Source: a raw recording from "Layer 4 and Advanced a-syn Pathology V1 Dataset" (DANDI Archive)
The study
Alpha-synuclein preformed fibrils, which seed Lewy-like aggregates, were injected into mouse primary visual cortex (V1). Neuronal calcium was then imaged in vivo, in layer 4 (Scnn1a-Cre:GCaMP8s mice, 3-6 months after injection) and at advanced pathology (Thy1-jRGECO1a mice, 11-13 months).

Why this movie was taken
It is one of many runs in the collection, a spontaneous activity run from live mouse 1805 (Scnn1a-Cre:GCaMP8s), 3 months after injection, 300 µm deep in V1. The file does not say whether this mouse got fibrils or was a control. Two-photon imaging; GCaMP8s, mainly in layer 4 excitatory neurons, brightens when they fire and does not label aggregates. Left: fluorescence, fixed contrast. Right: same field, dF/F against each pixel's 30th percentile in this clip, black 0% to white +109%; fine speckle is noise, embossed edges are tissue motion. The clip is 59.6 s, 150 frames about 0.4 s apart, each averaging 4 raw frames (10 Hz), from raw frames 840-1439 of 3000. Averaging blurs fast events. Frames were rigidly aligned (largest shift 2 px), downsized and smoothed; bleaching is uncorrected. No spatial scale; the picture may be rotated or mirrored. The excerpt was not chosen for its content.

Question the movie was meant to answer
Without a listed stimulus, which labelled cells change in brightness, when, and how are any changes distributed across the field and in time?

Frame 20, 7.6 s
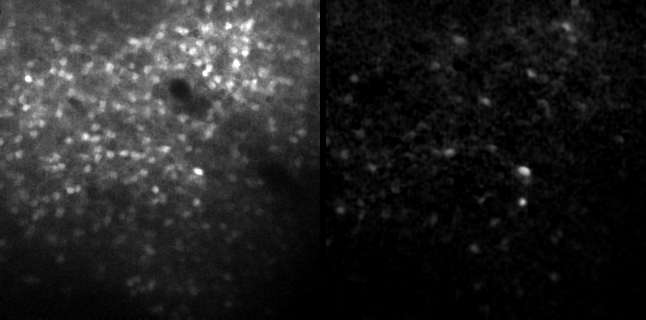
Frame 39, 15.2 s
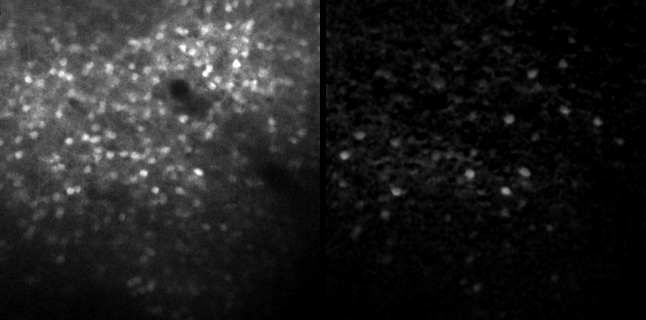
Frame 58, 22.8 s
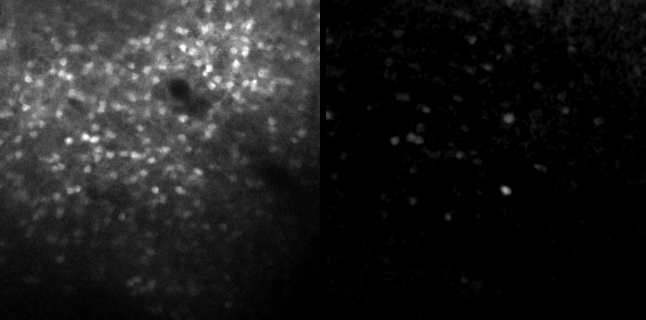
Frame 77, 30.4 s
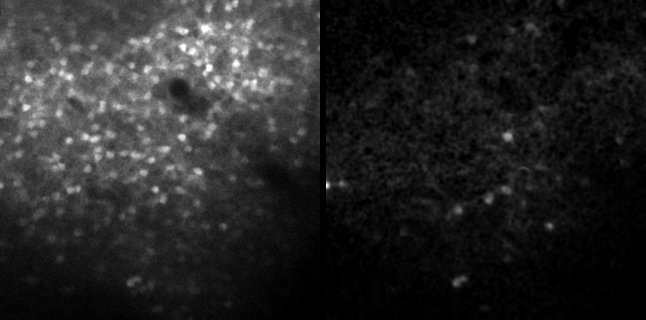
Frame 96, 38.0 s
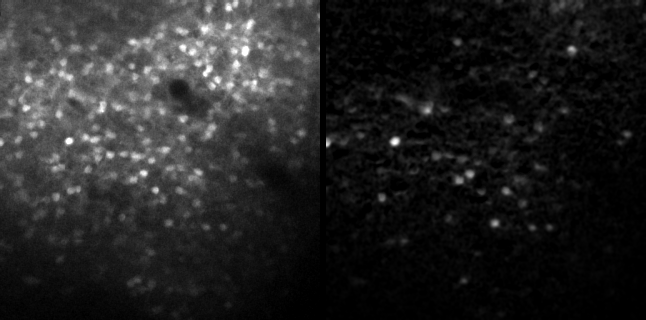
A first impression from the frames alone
The same distant pair of neurons is co-active in two separate episodes. Seen: the distant cell is the one already identified at 9.2 and 31.6 s. By position, the brightest trio cell also matches the soma that rises at 8.0 s. Both are raised at 10.0, 11.6, 13.6 and 15.2 s, largely quiet through 22 to 30 s, and strong again at 32.0 to 35.6 s, with several closer cells dark. The notes follow the cells singly and do not state that the pair returns. Inference: the two cells may share a selective input or belong to a sparse ensemble. Two episodes in one minute could still be chance among dozens of active cells.

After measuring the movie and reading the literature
Two distant visual neurons light up together twice
In one minute without a listed stimulus, two far-apart nerve cells in one mouse's visual cortex switched on together twice for several seconds each, but two shared switch-ons are too few to say that the cells are linked.

Stated first: the test that would settle this, correlation over the whole 3000-frame run, could not be run, because only a fifth of the run is available. No behaviour record exists. A null that respects the field's own rhythm of onsets went against a special link.

The first reader said that two widely separated neurons were active together in two episodes. The pixels bear this out, for one pair in one movie. The cells at (143,172) and (33,134), 116 px apart, rise at 8.2 and 8.6 s, stay bright for about 10 and 9 s, are silent from 22 to 30 s, and rise again at 31.2 and 31.5 s. Difference images show the same compact somata each time. Motion, neuropil, repeated frames and registration do not account for it. Display clipping only flattens the first cell's second peak.

Is the pairing special? Each cell is the other's best partner of 178, at r = 0.84 with no lag. Shifting every trace independently gives a repeated pair this well correlated in 0.7% of shuffles, or 2.7% in the bright region. Three cells were strongly raised in both episodes, more than expected at 0.4 dF/F (P 0.001-0.011). These favour shared drive.

Other measurements point the other way. Within the first plateau, in the gap and after 40 s, the two cells fluctuate no more alike than ordinary distant pairs. Twenty-three other distant pairs correlate as strongly. The second onset coincides with onsets in 16 cells, three times the usual number; the first does not. Drawing onsets from the field's own onset times makes a fully matching pair unremarkable (P 0.21-0.59). At lower thresholds the overlap of the two episodes is mostly near chance, and at 0.25-0.4 dF/F the two cells' onset lists differ by one onset. A third cell, missed by the reader, is raised in both windows but starts earlier.

I accept the observation and leave its cause open. Selective shared input or a small ensemble is the leading guess at about 42%, chance about 30%, a field-wide state change about 25%; all are inference. A short excerpt is the likeliest way for two coincidences to look like a rule.

None of five other movies had an equally strong repeated pair, but four had few repeatedly active cells. No same-mouse movie showed the same field. Recurring co-active sets in mouse visual cortex are well described (PMC8376248; PMC4460189). No paper for this dataset was found. Injection status is unknown, so nothing here speaks to synuclein.

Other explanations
1. Chance among slow, sparse traces (about 30%). For: a check nulls above; maximum far-pair r reaches 0.84 in 38% of shuffles when single-event pairs are included. Against: requiring two matched onsets plus high r makes it rare under plain shifts (0.7-2.7%).

2. Brain-state, movement or eye-position drive recruiting many cells (about 25%). For: the second onset falls in a field-wide rise, 16 cells within 2 frames against a mean of 5.2; the population-onset null makes this pair unremarkable. Locomotion changes V1 activity (PMC5030095). Against: the first onset has only 4 cells, and neither cell follows the population mean (r 0.22, 0.19). No behaviour record is available.

3. Neuropil, motion, focus or processing artefact (about 3%). Against: compact soma-shaped rises, r unchanged by correction, sub-pixel shifts. Projection: single plane, so none; out-of-focus light from a cell above or below cannot be excluded, but would have to affect two places at once. Averaging 4 raw frames hides any order below 0.4 s and smooths traces, which widens the chance range of r; it cannot place rises in two separate somata. Excerpting matters most: a 60 s window of a 300 s run can turn two coincidences into an apparent rule.

4. Fibril effect: not assessable, injection status is unknown.

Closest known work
Nearest: PMC8376248 (opened; passages read), Long-term stability of cortical ensembles. Same: two-photon imaging of mouse visual cortex, spontaneous activity, recurring co-active sets, pairwise coactivity tested against 1000 circular shifts. Differs: layer 2/3, 5 min sessions over weeks, many cells and repeats. What is left as new here is only the setting (Scnn1a-Cre GCaMP8s cells targeted to layer 4, one pair, two episodes).

PMC4460189 (opened; passages read). Same: subsets of V1 excitatory cells with correlated activity, which the authors say could reflect common input, recurrent connections or both. Differs: layer 2/3, enucleation study.

PMC8643497 (opened; passages read), the nearest fibril study. Pairwise correlations against circularly shifted data: no group difference when stationary, increased during whisking. Differs: somatosensory layer 2/3, striatal injection, 9 months.

PMC5030095 (opened; passages read). Locomotion modulates V1 layer 4 and 2/3 cells; bears on the state rival.

PMC4338011 (abstract only, not opened). Spontaneous pairwise correlations in mouse V1 rise under anaesthesia; the state of this mouse is not recorded.

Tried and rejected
Different cells in the two episodes: rejected by centroids and footprints. Neuropil: r unchanged for weights 0 to 1. Motion: shifts at most 0.5 px, unregistered r 0.845. A simple global signal: partial r 0.84, though this does not remove a state change that recruits selected cells.

Fast-residual correlation 0.60 (top 0.3% of distance-matched pairs) and derivative correlation 0.60 first looked like moment-to-moment coupling; detrending within separate windows removed most of it, so they mainly reflect the two sharp onsets. Correlation outside the episodes is 0.21.

The movie-wide excess of repeated far pairs (22 against 5.4 by shuffle) is mostly not about this pair: in the bright region it is 4 against 1.0, the rest involving dim cells in the lower field.

Correction: an earlier active-cells-only overlap figure (P = 0.53) used the wrong set sizes. Recomputed, 7 and 15 of 66 active cells, 3 in both, 1.6 expected, P = 0.19.

Mapping the cells onto same-mouse movies failed, mirrors included. An initial run failed on a library argument and was repeated.

